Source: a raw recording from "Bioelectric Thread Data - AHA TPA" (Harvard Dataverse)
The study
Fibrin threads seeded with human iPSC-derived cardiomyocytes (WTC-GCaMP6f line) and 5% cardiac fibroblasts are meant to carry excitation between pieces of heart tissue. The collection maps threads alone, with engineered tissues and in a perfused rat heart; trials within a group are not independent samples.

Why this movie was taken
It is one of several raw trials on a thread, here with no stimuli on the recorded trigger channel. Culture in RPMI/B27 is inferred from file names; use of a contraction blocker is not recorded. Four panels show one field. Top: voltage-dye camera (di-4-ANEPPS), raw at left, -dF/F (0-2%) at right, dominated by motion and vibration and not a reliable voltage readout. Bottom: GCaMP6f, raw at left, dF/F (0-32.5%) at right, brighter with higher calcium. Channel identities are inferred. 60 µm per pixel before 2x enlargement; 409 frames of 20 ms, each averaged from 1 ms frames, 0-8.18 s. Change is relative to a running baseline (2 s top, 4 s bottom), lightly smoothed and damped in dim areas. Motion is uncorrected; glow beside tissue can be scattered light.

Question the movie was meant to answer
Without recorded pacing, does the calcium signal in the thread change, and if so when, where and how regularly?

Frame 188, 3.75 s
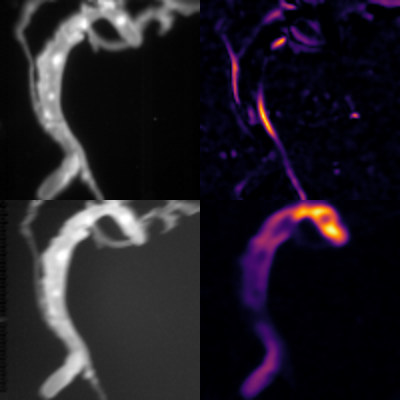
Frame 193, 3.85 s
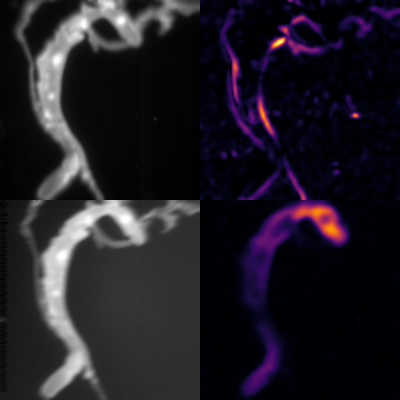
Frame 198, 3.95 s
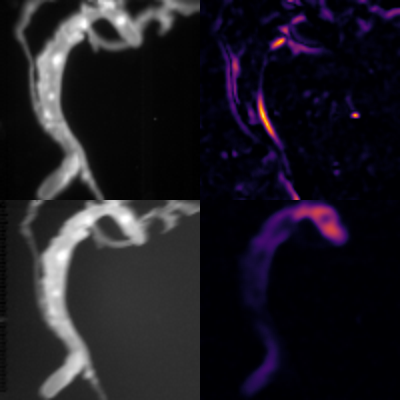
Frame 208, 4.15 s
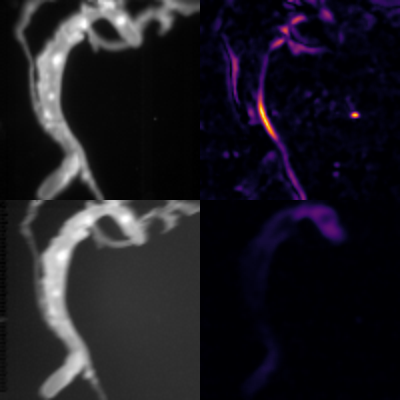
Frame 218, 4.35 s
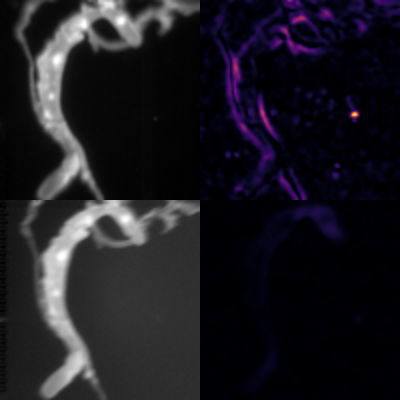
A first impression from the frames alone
Cardiomyocytes of the loop hold calcium up for longer than the rest of the thread, beyond what late recruitment explains. Seen: the arch and far limb are still at their peak at 3.53-3.65 s while the branch and main cable fall. They are the brightest tissue at 3.85-3.97 s and the last to fade at 4.35-4.67 s. The notes compare ages since local onset: at about 1.05 s the arch keeps more than a fifth of its peak, while the focus kept about a tenth. The branch, also recruited late, recovers nearly like the focus. The notes say the ranking recurs in three neighbouring trials, including one with the opposite activation order; those trials are not visible here. Known: transient length depends on action potential duration, sarcoplasmic reticulum release, SERCA and sodium-calcium exchange. Inference: the loop is a distinct functional region, perhaps through longer action potentials, slower removal, denser tissue, cooler bath or fewer fibroblasts. Such a gradient in one engineered thread would set up dispersion of recovery, which can favour conduction block at short intervals.

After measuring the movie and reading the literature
Loop end holds calcium near peak longer
In one lab-grown thread of human heart cells, calcium stayed near its peak longer at the looped end than in the opposite branch in all six recordings examined, whichever end fired first.

What causes this cannot be tested with these movies: there is no usable voltage, stain or temperature record, and all six recordings come from one thread. What is seen is firm. The arch of the loop has a longer calcium transient than the branch in 4 of 4 unpaced events, and its top in 2 of 2 paced movies, where every arch beat exceeds every branch beat (9 v 9 and 12 v 12).

I aligned each region of the raw GCaMP panel to its own upstroke over a fixed resting baseline. In the main movie the half-width was 0.714 s in the arch, 0.701 s in the far limb, 0.677 s in the upper cable, 0.615 s at the focus and 0.585 s in the branch. Late recruitment does not explain this: the ranking holds in trial 000, where the arch fires first (0.602 v 0.524 s), and under pacing from the arch end.

The movies are surface fluorescence, summed over depth, with 20 ms averaging and 60 µm pixels. Scattered light should smear regions together, and 20 ms averaging is short beside a 0.129 s gap. My first motion test failed a positive control; a second, which recovers imposed 0.05 and 0.2 px shifts, found at most 0.083 px, and correction changed half-widths by 0.004 s or less. Bleaching correction and the camera ratio also left the gap. Display baselines were not used.

Several results narrow the first reading. The loop is not a distinct territory: the arch exceeds the upper cable by only 0.037±0.013 s in main, the far limb is not separable from the upper cable in trial 000, and arch top and upper cable overlap at 1.6 Hz. The 'more than a fifth' at 1.05 s holds in main and about holds in 002, but not in 000 or 001. The gap looks smaller under pacing (0.051 and 0.028 s), but adding unchanged unpaced transients at those intervals gives 0.024-0.052 and 0.010-0.041 s, so this says nothing about rate dependence or conduction block.

In main about 0.085 of the 0.129 s gap lies above 90% of peak, while the decay constant is 5-10% longer. I infer a longer action potential or longer calcium entry and release (0.5) over slower removal (0.15), but both may contribute.

The record reports no such gradient and no source paper was found. The nearest opened paper, PMC13710728, describes action potentials lengthening toward the heads of engineered heart tissue; PMC4700458 shows long and short regions within cell clusters. What is left as new is small: a calcium version in a fibrin thread that keeps its ranking when activation reverses.

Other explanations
1. Late recruitment alone: came out against it; local alignment and reversed order in 000 and 1.3 Hz pacing keep the ranking. 0.02.
2. Motion, bleaching, baseline or background: motion correction with a passed positive control, ratio, wide ROI and linear baseline leave the arch-branch gap. 0.04 for arch-branch; about 0.2 for the small arch-upper-cable contrast.
3. Slower SERCA/NCX removal as main cause: tau only 5-10% longer, late fall 0.016-0.020 s longer. 0.15.
4. Cooler bath at the loop: no temperature map, cannot be tested; across trials tau and focus-to-arch delay (0.23-0.24 s) stay nearly flat while durations rise, unlike simple cooling over time, but a fixed spatial gradient is not excluded. 0.1.
5. Fewer fibroblasts, denser cells or different cell subtype: upstream of the plateau explanation, not an alternative; untested.
6. Electrotonic direction effect (near origin longer): may add to the paced trials but predicts the opposite in main. 0.05.
7. Indicator saturation: branch and knee reach equal or larger dF/F yet are shorter. 0.02.

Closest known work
Nearest, PMC13710728 (opened, passages): human iPSC engineered heart tissues; control tissues show a clear, beat-stable action-potential-duration gradient, longer toward the heads, with CaD80 maps and rate-dependent shortening. Same: fixed along-tissue duration gradient without disease. Differs: voltage gradient, dumbbell tissue, field pacing; the passages read report no calcium gradient kept under reversed activation.
PMC4700458 (opened, passages): hESC-cardiomyocyte clusters with distinct long and short action-potential regions at 90 bpm, not explained by activation delay. Differs: voltage, clusters.
PMC6004416 (opened, passages): cardiomyocytes on fibrin microthreads, calcium at 2-3 regions for conduction velocity; no regional duration in the passages read.
PMC6117587 (not opened, search opening only): transmural voltage and calcium gradients in mouse heart slices.
LEFT AS NEW: only that such a gradient appears in the calcium signal of one fibrin thread and keeps its ranking when the activation order reverses.

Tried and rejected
Rate-dependent shrinking of the gap: rejected as evidence; summed unpaced transients reproduce it. Phase-correlation displacement: failed its positive control, replaced by a gradient method. Late recruitment, motion, bleaching, brightness and amplitude as explanations: see above. Discrete loop territory: rejected. Phase-averaged paced maps: 25-31 ms bins, too coarse, replaced by beat-by-beat interpolation. Whole-map correlation of FW50 with activation time is unstable (-0.37 to +0.56). Not runnable here: voltage, staining, temperature, second thread, premature beat after rest, beat-to-beat repeatability at rest (one event per unpaced movie).

